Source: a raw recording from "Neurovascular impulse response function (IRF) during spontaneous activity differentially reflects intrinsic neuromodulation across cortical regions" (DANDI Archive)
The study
The authors use widefield imaging of dorsal cortex in awake, head-fixed mice to ask whether the coupling between spontaneous neuronal activity and haemodynamics depends on neuromodulation. Pupil, whisking and body movement track arousal.

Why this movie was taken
It is one of many resting-state recordings, not chosen for what it shows, so it may be uneventful. Female Thy1-jRGECO1a mouse, windows over both hemispheres, anterior up; no stimulus or drug is stated. Three panels show the same field: left, population neuronal calcium (jRGECO1a); middle, acetylcholine (GRAB-ACh); right, total haemoglobin (blood volume, from reflectance). Grey level is change from each pixel's clip median, brighter is more; black outside cortex is masked. Ranges: calcium -5.9 to +7.9% dF/F, GRAB -3.0 to +5.1% dF/F, haemoglobin -2.3 to +2.7 uM. Excerpt of 54 s, 181 frames, 0.3 s apart; every second middle and right frame is interpolated. Fluorescence is corrected for haemoglobin absorption, but vessel artefacts can remain; motion and bleaching are not corrected. Smoothed; single cells not resolved; no spatial scale. Pupil (recording median 27% of eye diameter) is 16-23% until 38 s, then 22-29%; movement is intermittent throughout.

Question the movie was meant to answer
How do spontaneous calcium, acetylcholine and blood volume vary over space and time, and how do they relate to each other and to arousal?

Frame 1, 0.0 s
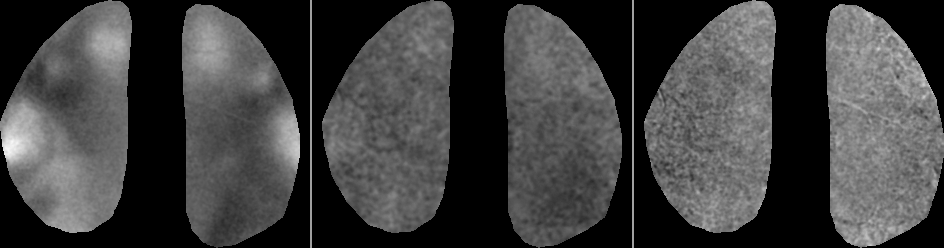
The dorsal cortex of this awake mouse is a sheet of linked motor, somatosensory and visual areas, with matching areas in the two hemispheres joined through the corpus callosum. jRGECO1a, expressed mainly in excitatory pyramidal neurons, reports their pooled spiking and dendritic calcium. GRAB-ACh reports acetylcholine, released largely by basal forebrain axons and known from other work to rise with arousal and movement. Active neurons and their neighbours signal arterioles to dilate, so total haemoglobin usually rises a second or so after local activity; neuromodulators can also act on vessels or change that coupling. The recording asks how these three signals move together without a stimulus.

At this moment neuronal activity is patchy and broadly bilateral. Calcium is high in a lateral patch of both hemispheres, probably whisker or neighbouring lateral sensory cortex, and in anteromedial, probably secondary motor, cortex, while the territory between is below its median. The lateral patch is stronger on one side, so the symmetry is imperfect. Acetylcholine lies near its median, somewhat lower in posterior cortex of one hemisphere, and fits the small pupil of low arousal. Blood volume shows no matching patches, perhaps because the vascular response lags; one frame cannot decide.

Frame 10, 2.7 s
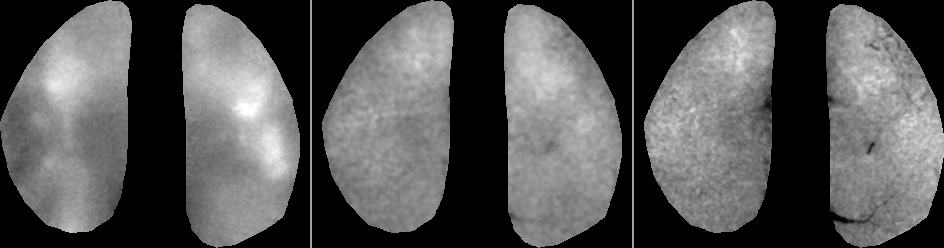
Cortical populations went quiet together and then fired in a broad, bilateral burst, probably around a movement. The first lateral and frontal calcium patches waxed and waned over about a second. By 1.8 s calcium was low across much of cortex, deepest in frontolateral and posterior, probably visual, areas. About 0.6 s later it surged in lateral and anterior cortex of both hemispheres, and now it is concentrated in patches over probable sensorimotor cortex, while one lateral patch has already collapsed. Silence then burst fits the synchronised network activity of low arousal, but body movement is well above its median in this two-second bin, so a twitch may have triggered the burst.

Acetylcholine sagged by about 1% dF/F during the quiet phase, then rose almost everywhere, most in anterior cortex, suggesting recruitment of basal forebrain axons, which fire with whisker movements in other work [PMC10238096]. Blood volume also brightens frontally and laterally, but so soon after the surge that dilation driven by it is doubtful. Surface veins and tissue along the midline darken on both sides without bright flanks. Draining veins lose blood early when mice start to move [PMC11931294], so venous emptying fits better than a sideways brain shift, though vertical motion is possible.

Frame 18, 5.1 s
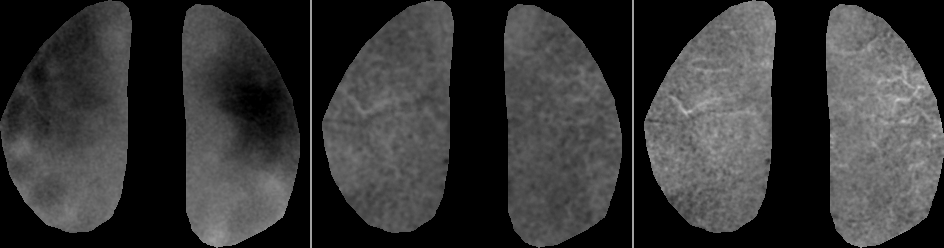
Acetylcholine and blood volume each rose and fell after the burst, and sensorimotor neurons then went silent. Acetylcholine peaked at 3.0 s, strongest in frontal cortex of one hemisphere, and fell back to its median by about 5 s. That suggests a short basal forebrain volley, cleared by acetylcholinesterase once release ended. Its peak coincides with the emptied midline veins, so it probably accompanies movement; mean blood volume was then barely raised, so haemoglobin alone does not explain it. The vessel pattern now in this signal is residual haemoglobin artefact.

Blood volume was highest around 3.6 s, about 1.2 s after the surge, in frontolateral and sensorimotor cortex, more strongly in that same hemisphere. Branching surface vessels stayed bright as the tissue around them faded, so real arterial dilation is likely, driven by neurons, acetylcholine or both.

Calcium lingered in weak, shifting patches until 4.2 s, then dropped within a second, deepest in that hemisphere's frontolateral and sensorimotor cortex; posterior cortex was spared. This is probably a regional down state, with pyramidal neurons losing recurrent drive as cholinergic tone also fell.

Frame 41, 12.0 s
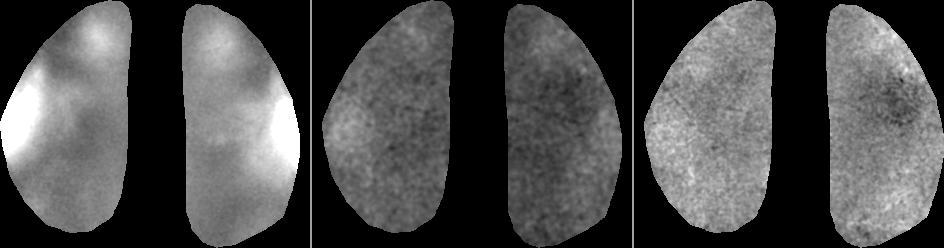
Silence and firing now alternate region by region, nearly mirrored across hemispheres, probably through callosal or shared thalamic drive. Acetylcholine fell to a trough at 6.0 s, yet sensorimotor calcium had recovered by 6.3 s, so falling tone need not have caused the silence. Lateral, frontolateral and sensorimotor cortex went quiet again on both sides at 7.8 s. Lateral cortex burst at 8.7 s, then mirrored frontolateral patches fired repeatedly from 9.0 to 10.5 s while lateral neurons fell silent. By 11.4 s the lateral areas, probably whisker or neighbouring somatosensory cortex, were firing again, and at 12.0 s they reach about 7–8% dF/F on both sides together with anteromedial motor cortex. This repeats the opening pattern. Whisking and body movement are at or below their medians from 8 to 12 s, which favours a network rebound over whisking.

Frontolateral blood volume climbed from 9.6 s, peaked at 10.2–10.8 s and outlasted the firing. That lag of about 1.2 s from the first patches is the clearest sign so far of local neurovascular coupling. Lateral blood volume is only starting to rise.

Acetylcholine rose briefly near 6.6 s, mainly in one hemisphere, but is otherwise low, fitting the small pupil. Its weak rise in active patches may be local release, residual haemoglobin or calcium-sensor crosstalk.

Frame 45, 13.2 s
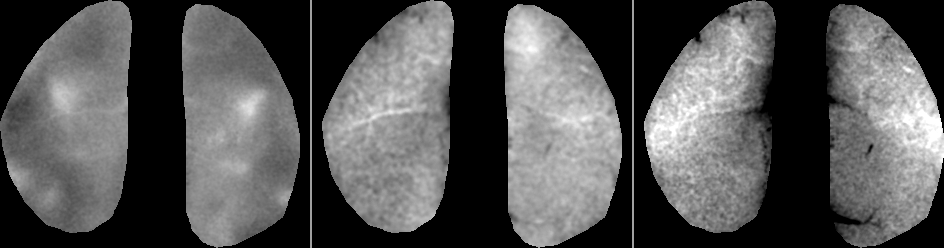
The lateral sensory burst breaks up and activity moves medially, while acetylcholine and blood volume climb. Lateral calcium dropped by about 40% within 0.3 s as firing spread into neighbouring cortex. It flared again at 12.6 s, in one hemisphere only, and then fell below its median. By 13.2 s activity is confined mainly to a small mirrored patch in each hemisphere, probably limb sensorimotor cortex. That handover fits lateral neurons recruiting connected areas before entering a down state, or a movement engaging the limbs; body movement and whisking are high in this two-second bin.

Blood volume brightened laterally on both sides from 12.6 s and is strongest now, about a second after the burst, supporting local neurovascular coupling here too. Acetylcholine rose across cortex between 12.6 and 13.2 s, most in anteromedial cortex of one hemisphere, so basal forebrain release probably followed the burst and accompanied the movement, as it did near 3 s. The midline veins darken again while lateral tissue brightens, so venous emptying and local dilation occur together. Bright vessel lines in the acetylcholine signal are haemoglobin artefact, so its exact size is uncertain.

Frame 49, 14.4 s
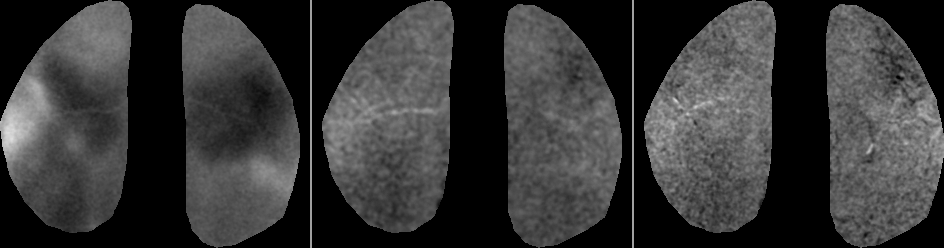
Posterior and then sensorimotor cortex fall quiet, while lateral sensory neurons in one hemisphere fire again. The mirrored limb patches fade first, lasting longer on one side, and by 13.8 s weak activity spreads broadly. Posterior, probably visual and retrosplenial, calcium then drops, in one hemisphere first and in both by 14.1 s. At 14.4 s sensorimotor cortex is silent too, more extensively in one hemisphere, while posterior cortex has recovered only partly and only on that side. Since small frontolateral dips had already appeared at 14.1 s, this may be a travelling down state or overlapping local ones. The strong lateral burst in the opposite hemisphere has only a weak, more posterior counterpart, so callosal or thalamic drive does not force symmetry.

Acetylcholine declines across cortex, as expected if release stopped and acetylcholinesterase cleared it. Lateral blood volume is still well raised at 13.8 s, after the midline veins have refilled, and returns to near its median only by 14.4 s. The lateral response therefore outlasts the movement sign, which supports coupled dilation. The new burst has no clear blood-volume response yet.

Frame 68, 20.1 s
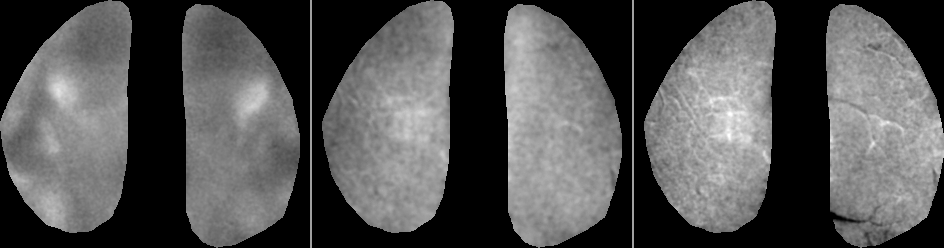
Local firing alternates with silence, and twice acetylcholine rises across cortex. Sensorimotor cortex recovered from its silence by 15.3 s with frontolateral firing in both hemispheres, stronger in one, and was near its median by 16.2 s, when blood volume was broadly raised. Frontolateral neurons were deeply silent on both sides at 17.4 s and again at 18.9 s. In between, one hemisphere's lateral cortex burst at 18.3 s. By 19.2 s medial, probably limb or parietal, cortex was firing on both sides, and compact mirrored patches, probably in motor or limb/face cortex, are active now, probably through callosal or shared thalamic drive.

Blood volume supports local coupling: it brightened over the lateral burst about 0.9 s later, and is now rising over the medial territory that fired from 19.2 s, so far more on one side.

Acetylcholine rose at 15.3–15.6 s and again from 19.5 s, both times with emptied midline veins and in two-second bins with raised body movement. Movement-linked basal forebrain release is likely, despite the small pupil. Its focal rise over the medial patch probably includes haemoglobin artefact.

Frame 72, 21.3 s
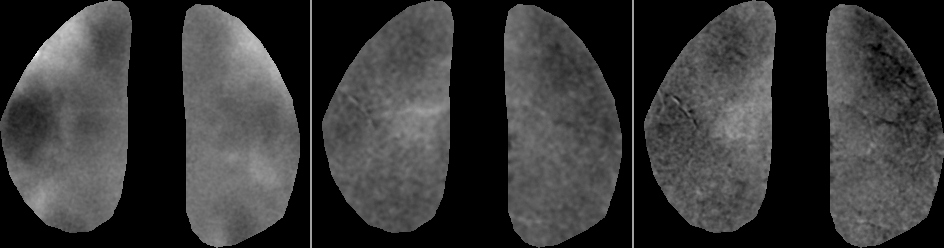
Firing passes from the mirrored motor or limb/face patches to frontolateral cortex, while blood volume and acetylcholine drain away. Patch neurons weaken by 20.4 s and in one hemisphere drop below their median by 20.7 s, suggesting local down states. Weak firing shifts into lateral and posterior areas; then, within 0.3 s, frontolateral neurons fire on both sides as one hemisphere's lateral cortex goes silent.

Blood volume peaks at 20.4 s, strongest over the medial limb or parietal cortex on both sides, 0.6–1.2 s after it fired, and the hemisphere that fired harder has the larger rise. Branching vessels brighten in the opposite hemisphere too. Frontolateral blood volume is now lowest just where neurons have begun firing, so it probably reflects earlier quiet and vascular recoil. The fall is cortex-wide, by well over 1 µM in about a second, without the midline vein darkening seen with movements, so a passive return or brief constriction is more likely than motion.

Acetylcholine declines with it, consistent with clearance; its bright transverse vessel is haemoglobin artefact, making the lingering medial rise doubtful.

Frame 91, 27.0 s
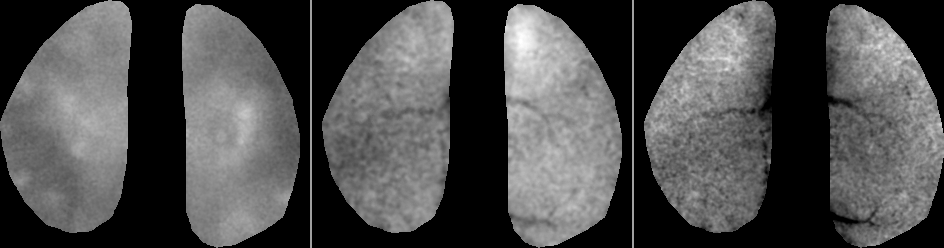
Cortex passed through frontolateral and broad bursts, a deep silence and a second regional one, and acetylcholine then rose as neurons recovered. Frontolateral neurons fired strongly on both sides at 21.9–22.5 s while lateral cortex was quiet; by 23.1 s firing was widespread, strongest laterally, then contracted. Silence struck one hemisphere's frontolateral cortex at 24.3 s and both hemispheres, including posterior cortex, at 24.6 s. Lateral cortex burst on both sides at 25.5 s, and at 26.1 s frontolateral and lateral cortex fell deeply silent while posterior cortex stayed active, probably a regional down state. Now weak mirrored firing, probably in limb cortex, marks partial recovery.

Blood volume rose frontolaterally by 22.8–23.1 s, about 0.9 s after firing began there, then broadly at 24.0 s, about 0.9 s after the wider burst. Bright branching vessels support dilation, and acetylcholine was only modestly raised, so neuronal drive may suffice.

Acetylcholine was low at 25.2 s and is now high, most in the anteromedial cortex that has given the larger signal in every rise so far, so unequal sensor expression may set that pattern. Midline veins emptied equally at 23.4 s with little acetylcholine rise, favouring some real basal forebrain release now.

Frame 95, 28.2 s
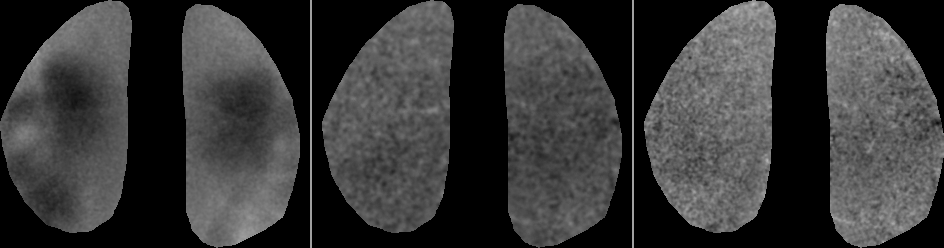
Sensorimotor cortex falls silent on both sides after a posterior dip, as near 14 s, while acetylcholine drops. The limb patches fade and lateral neurons in one hemisphere fire at 27.3 s. Posterior, probably visual and retrosplenial, calcium dips in both hemispheres by 27.6 s, and sensorimotor neurons shut down on both sides by 27.9 s, equally deep in probable limb cortex. Posterior cortex has since recovered on one side only. This could be a down state passed on through callosal or thalamic links, or separate local ones. Lateral cortex is spared the deepest silence.

Acetylcholine loses most of its rise in one hemisphere by 27.6 s, including the anteromedial peak, more slowly in the other, and is below its median now. Clearance would explain the fall, and the midline veins refill over the same interval, as expected if a brief movement has ended. Falling cholinergic tone may favour silence, yet frontolateral neurons fired during the decline at 21.3 s.

Blood volume rises broadly to a peak at 27.6 s and is back near its median now. It is largest over the limb cortex that fired at 26.4 s and small over its mirror, which did not, so some local coupling is visible; the weak firing at 27.0–27.3 s has no separate response.

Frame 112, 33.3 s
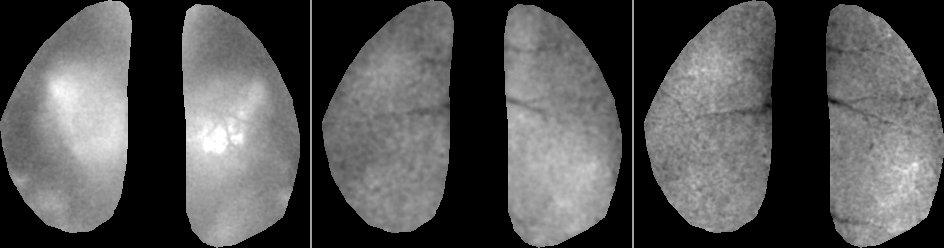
Sensorimotor neurons recover from the down state, cycle through further deep silences, and now fire strongly over medial, probably limb and parietal, cortex on both sides. A lateral to posterolateral patch fired at 29.1 s, more strongly in one hemisphere, while frontolateral cortex was silent. Small mirrored medial patches shut down by 30.6 s, frontolateral and limb cortex fell deeply silent on both sides at 30.9 s, and one hemisphere's lateral cortex at 31.2–31.8 s. Firing returned at 32.1–32.4 s, a second bilateral sensorimotor silence interrupted it at 32.7 s, and the medial burst followed within 0.6 s. Mirrored pauses again favour callosal or thalamic coordination, with rebound or movement possibly driving the burst.

Blood volume recovered everywhere by 30.0 s rather than over the 29.1 s patch alone. It is now raised frontally where neurons fired at 32.1–32.4 s, and most strongly over the posterolateral cortex that fired at 32.1 and 33.0 s in the opposite hemisphere, fitting local coupling. The strong medial burst has no clear response yet.

Acetylcholine was lowest at 32.4 s, before the last silence, and rises only with the burst, so it does not appear to start it. Basal forebrain release is likely, but the posterior peak overlaps raised haemoglobin.

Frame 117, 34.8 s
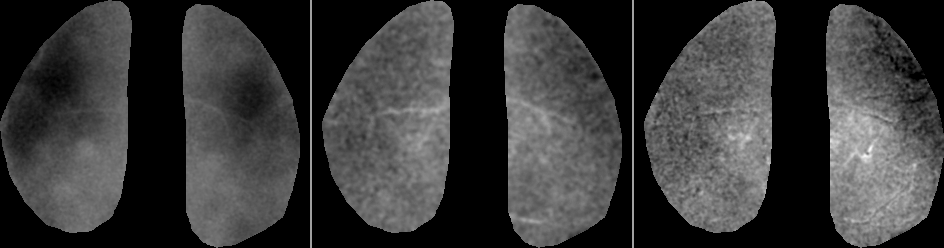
Medial neurons finish their burst, and its vascular response now appears while sensorimotor cortex falls silent. The probable limb and parietal burst fades first in one hemisphere but peaks at 33.6 s in the other, leaving a small remnant by 33.9 s. One hemisphere's lateral neurons fire briefly at 33.9–34.2 s while the opposite lateral cortex is dipping. Frontolateral neurons then shut down on both sides, deepest now, with posterior cortex spared: probably another regional down state.

Blood volume rises over the medial territory on both sides to about 1.8 µM at 34.2 s, about 0.6 s after the calcium peak. Branching vessels stay bright there as frontal blood volume drops and the midline veins refill. The response peaks at nearly the same height on both sides but lasts longer in the hemisphere that fired longer, making this some of the clearest local neurovascular coupling so far.

Acetylcholine peaked at 33.6 s with the burst, strongest in that same hemisphere, and declines as silence sets in, consistent with clearance. Vein darkening was weaker than at 27.0 s although this rise was larger, so movement artefact does not scale with it. Its bright transverse vessels are haemoglobin artefact.

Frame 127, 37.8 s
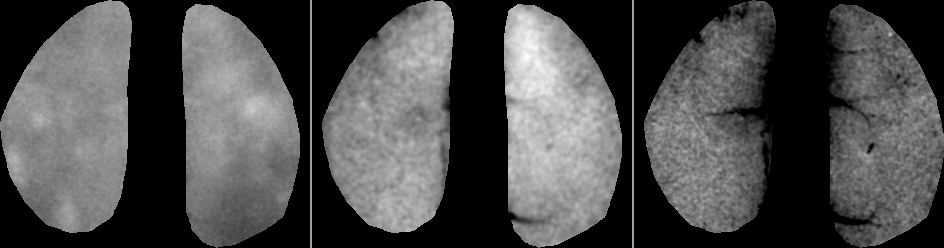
Cortex leaves the down state through lateral bursts that alternate between hemispheres, then acetylcholine surges. One hemisphere's lateral sensory neurons fire at 35.1 s, the other's at 35.4 s beside still-silent frontolateral cortex, and the first side's sensorimotor-lateral cortex again at 35.7 s, narrowing to its lateral margin by 36.3 s with silence medial to it. The second hemisphere bursts by 36.9 s, peaks at 37.2 s and is quiet by 37.5 s. Alternation at 0.3 s again argues against obligatory callosal symmetry; separate sensory or movement inputs could also produce it.

Blood volume falls across cortex to about 1 µM below its median at 35.4 s, lowest frontally, about 0.6 s after the sensorimotor silence; reduced drive or vascular undershoot could explain it. Lateral vessels brighten near 36.3 s, about 0.6 s after the 35.7 s burst, consistent with local dilation; the later burst has no clear response yet.

Acetylcholine is lowest frontally at 35.4 s, makes a small rise at 36.6 s, then climbs sharply between 37.2 and 37.8 s, most in the usual anteromedial area, while calcium is moderate. Pupil dilation beginning around now supports basal forebrain release with rising arousal. The midline veins empty strongly, suggesting movement, and mean blood volume is below its median, so raised haemoglobin does not create the rise.

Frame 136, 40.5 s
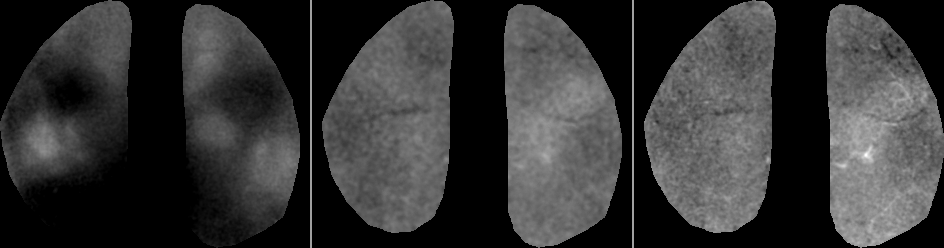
A strong bilateral sensorimotor burst accompanies movement and the acetylcholine surge, dilates vessels locally, and gives way to widespread silence. From 38.4 to 39.0 s neurons fire intensely over probable limb and adjoining sensorimotor cortex, lifting mean calcium by over 4% dF/F, the most so far, as whisking, body movement and pupil size rise together. Firing contracts frontolaterally in one hemisphere but stays medial, with an anterolateral extension, in the other, fading to weak lateral activity by 39.6 s. By 40.5 s calcium is very low across much of cortex, this time including posterior, probably visual and retrosplenial, areas; lateral patches on both sides and one medial patch escape. The pupil is still large but movement has stopped, so this down state follows the end of the movement rather than a return to low pupil-linked arousal.

Acetylcholine rises further until 38.4–39.0 s as the midline veins refill, favouring real basal forebrain release; it falls by 40.2 s, consistent with clearance. Calcium-sensor crosstalk of 3–9% [PMC11177117] is too small to explain a rise of 3–4%. Its bright branches remain haemoglobin artefact.

Blood volume over one medial patch peaks near 39.6 s, about a second after the burst, and persists into the silence. The other hemisphere fired almost as hard but responds less, so coupling is spatially uneven.

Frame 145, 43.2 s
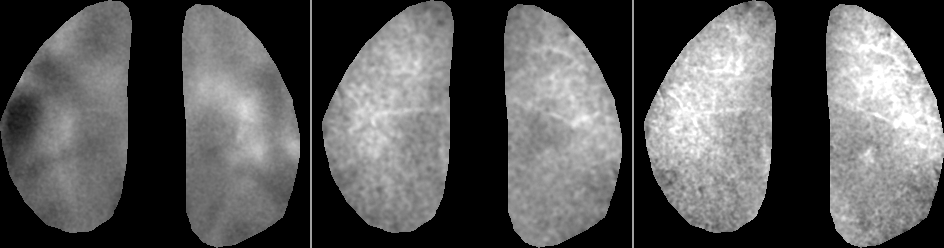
Cortex leaves the down state through repeated bilateral lateral bursts that come to involve frontal areas and are followed by a large rise in blood volume. The lateral patches that had escaped the silence shut down by 40.8 s as medial and anterior neurons recover, while posterior cortex stays silent until after 41.4 s. Lateral, probably whisker or neighbouring sensory, cortex fires briefly on both sides at 41.1 s, pauses, and fires harder from 42.0 s, peaking in one hemisphere at 42.3 s and the other at 42.6 s. Anteromedial motor cortex is already active at 42.0 s and is joined to lateral cortex by mirrored bands at 42.6 s; sensory-to-motor connections or shared drive could link them. By 43.2 s one lateral area is silent while weaker firing persists more medially.

The previous medial vascular response fades by 42.0 s. Blood volume is now high frontally and laterally, about 0.6–0.9 s after the burst, with a much weaker rise in posteromedial cortex. This match, with bright rather than dark vessels, favours coupled dilation.

Acetylcholine is lowest around 42.0–42.3 s, so a fresh surge does not appear to start the burst. Its later rise fits basal forebrain release, but its map closely follows raised haemoglobin and bright vessels, leaving its size uncertain.

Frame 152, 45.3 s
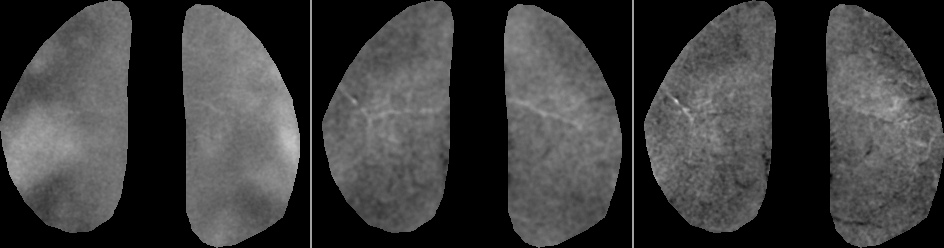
Neurons recover from the lateral silence and fire in shifting mirrored patches, while a brief cholinergic surge peaks and clears. Silence spreads along one frontolateral margin at 43.5 s, but by 43.8 s sensorimotor patches fire on both sides. By 44.4 s mirrored oblique bands are active together with posterior, probably visual, patches. Posterior cortex then drops slightly below its median on both sides within 0.3 s while lateral and sensorimotor neurons keep firing. Now lateral cortex stays active beside a mild frontolateral dip in one hemisphere, so dips remain regional even with the larger pupil.

Acetylcholine peaks at 43.8 s, most in the usual anteromedial area, where blood volume is not highest, so haemoglobin alone cannot explain the rise. Midline veins empty at 43.8 s, suggesting movement, but acetylcholine was already high at 43.2 s before they did and is still raised at 44.4 s when they have largely refilled, favouring basal forebrain release before clearance.

Frontolateral blood volume drains between 44.4 and 45.0 s, as the earlier burst's response ends. The 44.4 s posterior patches evoke no clear vascular rise.

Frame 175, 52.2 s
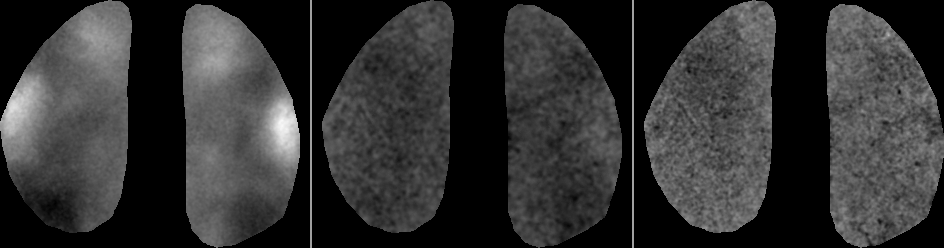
Sensorimotor neurons fall silent twice, with a frontolateral burst and acetylcholine surges around them, then rebound into a mirrored lateral burst. From 45.9 to 46.8 s one hemisphere's sensorimotor cortex is silent while anterior neurons stay active; at 47.1 s frontolateral cortex fires strongly on both sides, about 5–6% dF/F. A deeper silence at 49.8 s has a weaker mirror. Lateral cortex recovers by 50.7–51.0 s with small frontolateral patches; now lateral, probably whisker or neighbouring sensory, cortex fires strongly with anteromedial motor cortex while posterior cortex is silent. This repeats the pattern at 12.0 s, suggesting recurring sensory-motor co-activation after a regional silence, by rebound or whisking.

Acetylcholine is lowest at 46.8 s, peaks at 48.0 s, most in the usual anteromedial area, and rises again at 50.4 s as midline veins empty. Movement-linked basal forebrain release is likely. It is low again now, so this burst needs no concurrent surge.

Blood volume is locally low over the silenced sensorimotor territory at 46.2–47.4 s and again at 50.4 s, perhaps from reduced neuronal drive. It rises frontolaterally at 48.0 s, about 0.9 s after the burst there, as local coupling predicts. The current burst has no clear vascular response yet.

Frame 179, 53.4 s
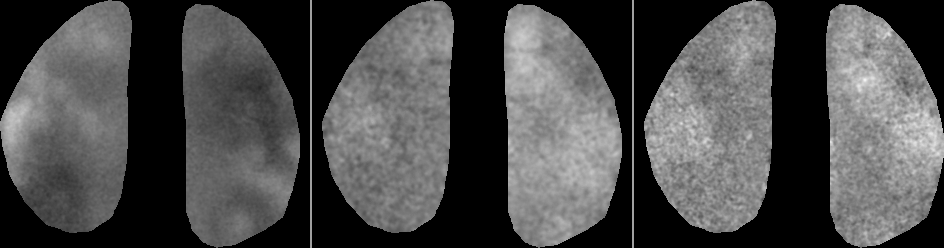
The bilateral lateral burst collapses, the sensorimotor cortex beside it goes through silence and rebound, and acetylcholine and blood volume rise afterwards. By 52.5 s, frontolateral and sensorimotor neurons are deeply silent in one hemisphere, with a smaller mirrored dip in the other. Within 0.3 s that same territory fires broadly, suggesting rebound from a local down state or fresh input. Firing then shrinks to a focal patch with a weaker mirror at 53.1 s, and is gone by 53.4 s as the opposite lateral cortex fires again.

Acetylcholine stays low through the rebound, so no surge appears to start it. Its rise at 53.1–53.4 s, larger in the hemisphere that rebounds but also the one that gives the larger signal in earlier rises, comes with only weak midline vein darkening, favouring real basal forebrain release, though its lateral part overlaps raised haemoglobin.

Blood volume brightens laterally on both sides about 1.2 s after the burst, and over the rebound territory about 0.6 s after firing there. As at 13.2 s, this supports local coupling.

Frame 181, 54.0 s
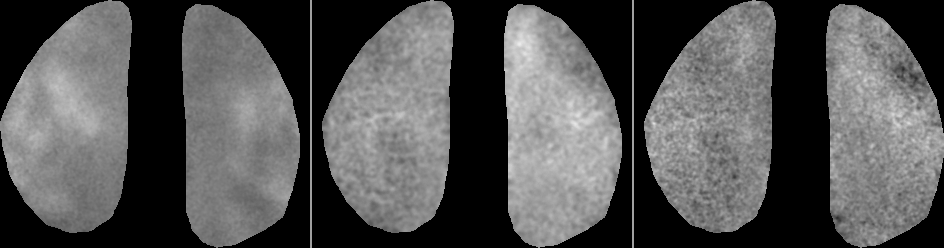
Sensorimotor neurons recover from silence within 0.3 s and fire in mirrored patches, while acetylcholine keeps rising and the vascular response begins to drain. By 53.7 s one hemisphere's lateral burst has ended and firing is focused in neighbouring, probably limb or face, sensorimotor cortex. A weaker oblique band fires in the opposite hemisphere, where lateral neurons go quiet. By 54.0 s both bands are broader and weaker, and lateral activity partly returns, again suggesting callosal or shared thalamic coordination with unequal strength.

Acetylcholine reaches about 2% dF/F by the last frame, peaking in anteromedial cortex of the hemisphere that fires less. That side has given the larger signal in every earlier rise, so sensor expression or a fixed regional bias, rather than local calcium, probably sets the pattern. The rise continues as blood volume levels off, and body movement is high in this bin, supporting real basal forebrain release, though its fine bright lines are vessel artefact.

Lateral blood volume subsides in one hemisphere and changes little in the other. Frontolateral blood volume becomes lowest in one hemisphere about 0.6 s after the silence there, probably from reduced drive or vascular undershoot. The new firing has no clear vascular response before the clip ends.

